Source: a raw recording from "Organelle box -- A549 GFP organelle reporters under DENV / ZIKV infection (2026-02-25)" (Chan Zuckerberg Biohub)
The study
Live A549 human lung adenocarcinoma cells, each well carrying one GFP-tagged organelle marker (EDC4, MAP1LC3B, NCLN, ATP1B3 or GOLGA2), were imaged in 3D every 6 h on a spinning-disk confocal in two uninfected wells, a Dengue-infected well and a Zika-infected well.

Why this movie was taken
It is one of 8 NCLN fields from the Zika well (D3), in a collection that allows comparison with Dengue (C3) and uninfected (A3, B3) fields. Left, GFP-tagged NCLN, marking endoplasmic reticulum, as a maximum projection that may not span the full cell depth (gamma 0.7; brightest parts can saturate). Right, label-free phase of the same field, one plane, reconstructed from brightfield. Scale 0.352 µm per pixel. There are only 4 frames, at 0, 6, 12 and 18 h after the first; filming began a few hours after virus was added, dose not given. No channel reports which cells are infected. Cells can move, divide or detach unseen between frames. Bleaching, drift and focus are uncorrected. Fields of one well may overlap and are not independent replicates. The field was not chosen for what it shows.

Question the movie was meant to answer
Do the distribution and brightness of the NCLN marker, and the shape and number of the cells, change over 18 h in a Zika-infected well, and if so, how?

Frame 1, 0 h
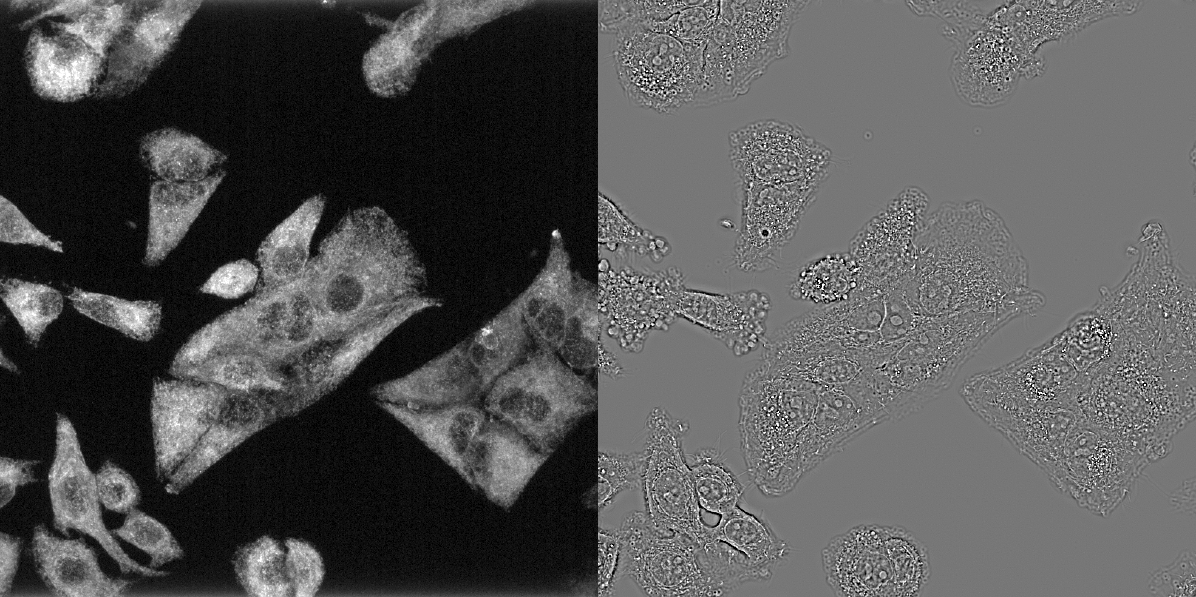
These A549 cells are lung epithelial cells growing as flat, cohesive islands with smaller single cells between them. GFP-tagged NCLN (nicalin) reports their endoplasmic reticulum (ER). In other work, nicalin sits in the ER membrane with NOMO and TMEM147, as part of the machinery that helps ribosomes insert proteins with many membrane spans (PMC7505659). Zika depends on this organelle: its RNA is translated there into a multi-spanning polyprotein, and it folds ER membrane into replication compartments, often gathered beside the nucleus (PMC10754076). The experiment asks whether that takeover, or the stress and death it can cause, becomes visible over 18 h.

For now, the ER fills most spread cells out to their thin margins and leaves the nuclei as dimmer ovals, not fully dark because the projection includes ER above or below them. No ER mass beside the nucleus is shared by most cells. The compact cell against the central island is brighter, probably because its ER is stacked in a thicker body. Several cells, most clearly at the left, have knobbly, bleb-like edges in phase; uninfected cells of this experiment show the same edges, so these report active margins or handling stress rather than infection. A dense granular body with NCLN-bright specks already sits on the upper edge of the right-hand island, probably debris or a dying cell. A few hours after virus addition, this is an early reference state rather than a true pre-infection baseline.

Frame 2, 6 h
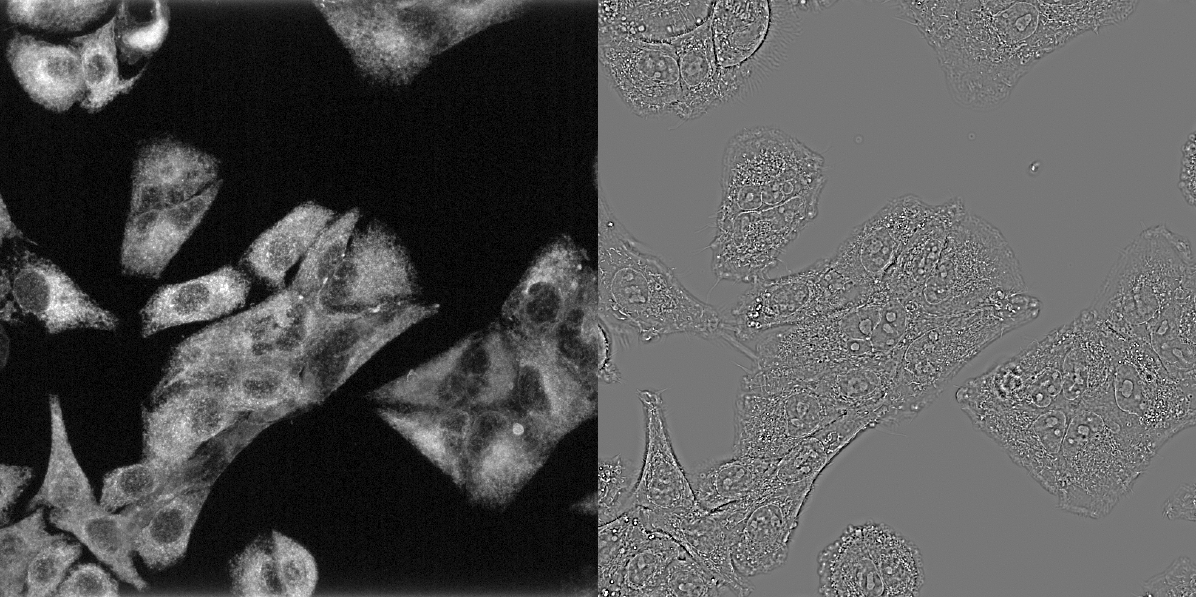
The cells are mostly spreading and joining up, with no field-wide ER collapse or cell loss, but in a few the ER begins to gather. In the isolated pair, NCLN is concentrating into a mass beside each group of nuclei as the cells spread, and less of it lies toward the edges. In the right-hand island one cell has a rounded ER mass, with a separate bright NCLN sphere about 4 µm across nearby. In other work Zika gathers ER into clusters like these (PMC10754076), but an ER mass on one side of the nucleus is also ordinary polarity, as the cell at the left may show.

The lower-left cells now touch the central island, closing the gap between them by migration, spreading, perhaps division. The compact bright cell is gone from its place; a longer, flatter cell beside the island, with a clear nuclear outline, is probably the same one. If so, thickness explains much of its earlier brightness. The blebby margins at the left have also given way to a smoother, spread cell, which favours reversible edge activity over death, although identities are uncertain across 6 h.

At the upper left, one cell has a smooth, sharp edge and a fan of fine fibres beyond it, as if it has drawn in its margin and left retraction fibres on the substrate. Its ER is packed into a bright crescent beside an ER-poor space that phase shows full of granular material, so it need not be a clear vacuole.

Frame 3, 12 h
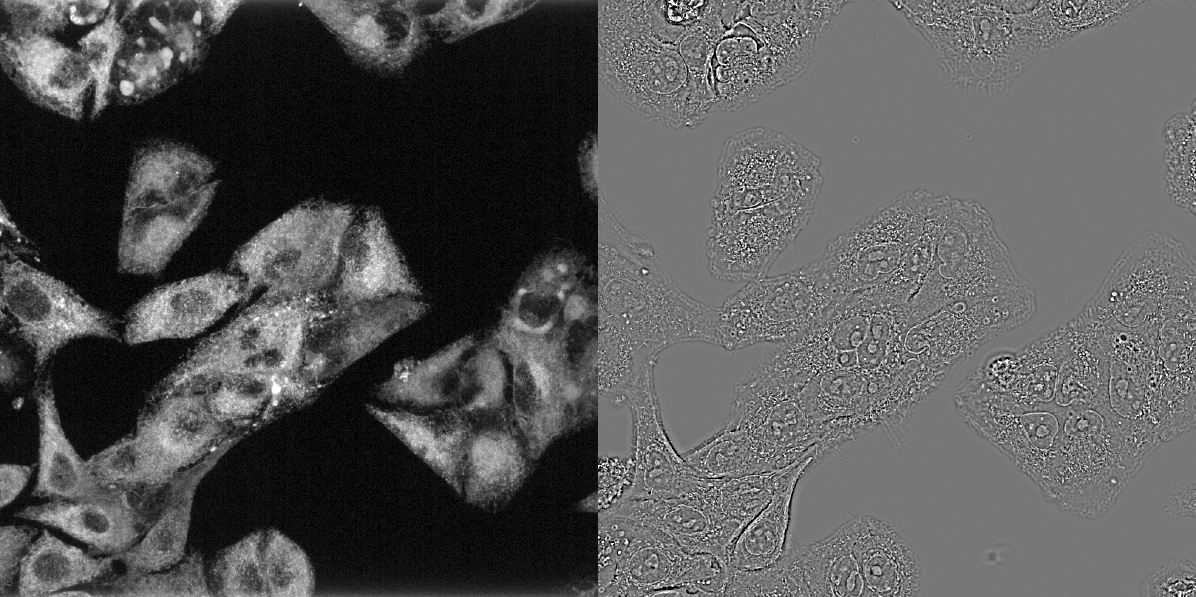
The ER is now condensing into compact round bodies in a subset of cells, while most stay spread and attached. The strongest case is the upper-left cluster: where a smooth-edged cell with a bright ER crescent stood at 6 h, NCLN now forms large round blobs in an otherwise ER-poor cytoplasm. Phase shows a broad, thin margin there, so the ER has drawn in while the cluster remains spread. Beside it, at the field edge, a dense granular body ringed by bright NCLN is more likely a dying cell or debris.

In the right-hand island, NCLN gathers into a compact rounded mass in one cell, and in another into a bright arc hugging the nucleus with round bodies beside it. A cell of the upper-right group has a similar ball, about 10 µm across, against its nucleus. Compact NCLN bodies more than double from 6 h and are several times commoner than in three uninfected fields at this time, where cells crowd more. Zika-driven ER clustering therefore becomes more likely than crowding alone, although which cells are infected is unknown.

The left cell's ER is less one-sided than at 6 h, so that asymmetry may have been ordinary polarity. It now reaches the spindle cell below, enclosing a cell-free gap, so adhesion and motility persist. New bright specks in the central island could be ER clumps or debris.

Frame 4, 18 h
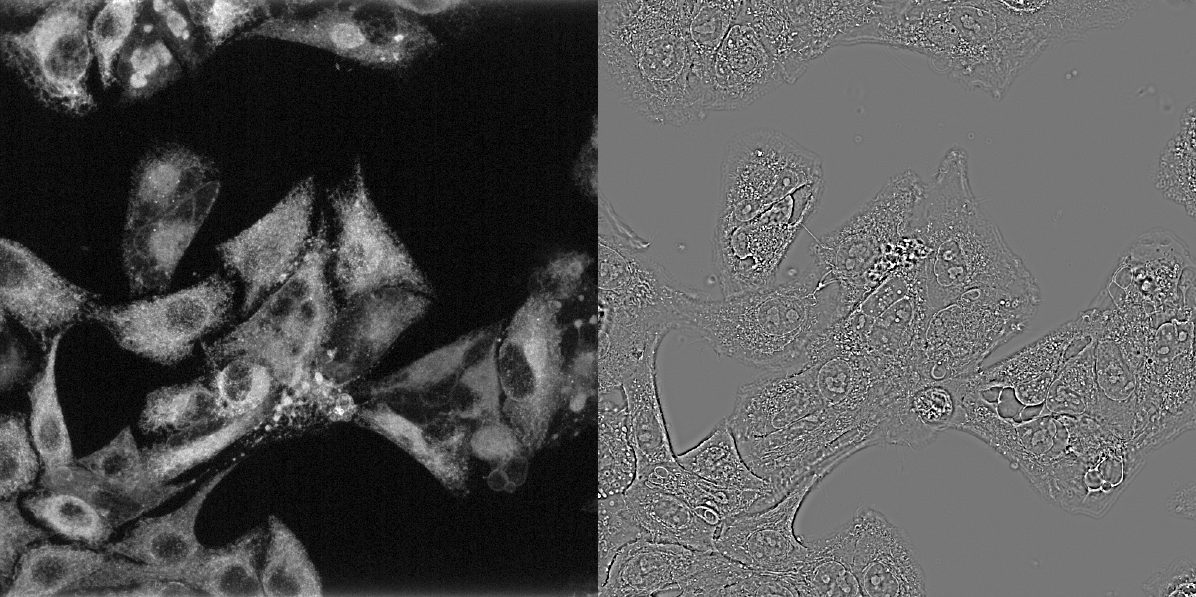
ER concentration is now clearest, in a minority of cells whose neighbours keep moving and adhering. In the isolated pair, NCLN is drawn into one compact mass of roughly 160–190 µm² per cell, leaving thin strands in margins that phase shows are still spread. In other work Zika makes just this change, a perinuclear ER mass of 50–300 µm² amid a sparser network (PMC10754076). Sharp-edged clear compartments have opened beside the pair's nuclei and within the right-hand island. At that island's lower edge, vacuoles about 6–7 µm across are lined by NCLN and lie inside the cell's thin margin, which suggests dilated ER; Zika can cause ER-derived vacuoles in other work (PMC6971992).

In the central island, one cell's ER forms a dense crescent around its nucleus, which could be the same process or simple polarity. The upper-left cell is not cleared: it keeps several large NCLN masses in an ER-poor cytoplasm, and only the dense body at the field edge is gone from view.

The right-hand island has reached the central one, and at the bridge NCLN forms many round bodies beside a granular body in phase. A similar body was on the right-hand island in every earlier frame, so debris or a dying cell carried to the contact is likely, with vesiculating ER in stressed cells another possibility. Uninfected fields also hold granular bodies, but three examined show neither the vacuoles nor the emptied margins around smooth ER masses. That favours infection without proving it.

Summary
Nicalin sits in the ER membrane and, in other work, helps ribosomes insert multi-span proteins (PMC7505659). Zika makes its polyprotein and replication compartments from the same membrane, so infection could reshape this marker. At 0 h the ER filled most spread cells to their margins and the cells lay in separate islands. By 6 h the lower-left cells had joined the central island, a compact bright cell had probably flattened, and ER had begun to gather beside nuclei in a few cells. At 12 h NCLN formed large round blobs in the upper-left cluster and compact masses or arcs in other cells, while neighbours closed a ring around a cell-free gap. By 18 h the isolated pair had most of its bright ER in one mass per cell with sparse strands around it, clear compartments and NCLN-lined vacuoles had appeared, and the right-hand and central islands met at a cluster of round NCLN bodies. ER concentration thus progressed in a minority of cells while most stayed attached and motile.

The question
The movie answers it partly. NCLN distribution changed in a minority of cells, from 6 h and mainly at 12 and 18 h: compact masses, round bodies, emptied margins and vacuoles. An automated count of compact bodies, which includes some debris, went 9, 11, 25, 21 here. Two other Zika fields also rose, to 22 and 32 at 18 h, while three uninfected fields ended at 4–6. Median NCLN brightness over cells fell by about 20%, but uninfected fields fell by 11–16%, so bleaching or spreading explains much of it and no clear Zika effect on total brightness emerges. Cells spread, narrowed and joined islands from 6 h onward. Their number cannot be followed securely, because cells cross the field edge and may divide or detach between frames, but there was no mass loss. The comparison favours Zika as the cause of the ER concentration, but with one Zika well and no infection reporter it cannot prove it.

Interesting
1. In the isolated pair, ER concentrates step by step beside the nuclei while phase shows the cells still spread. By 18 h each mass is about 160–190 µm², within the 50–300 µm² of Zika main replication compartments in HeLa cells (PMC10754076). Confidence is moderate that this is viral remodelling; stress or ordinary polarity remain possible. Fixing such cells and staining dsRNA and viral NS3 would test it.

2. NCLN-lined vacuoles on the right-hand island, and clear compartments there and in the pair, appear only at 18 h. They may be dilated ER, as in the paraptosis-like death described for Zika (PMC6971992), or gaps between retracting cells in the case of the clear compartments. Confidence is moderate for the lined vacuoles and low for the rest. A luminal ER dye, a membrane dye and frames every few minutes would separate these.

3. Round NCLN bodies surround a granular body where the islands meet at 18 h. Similar granular bodies were present from 0 h and occur in uninfected fields, so debris uptake is moderately likely, though neighbours' own ER may be vesiculating. Mixing tagged and untagged cells, with a lysosome dye and faster imaging, would show whose ER it is.

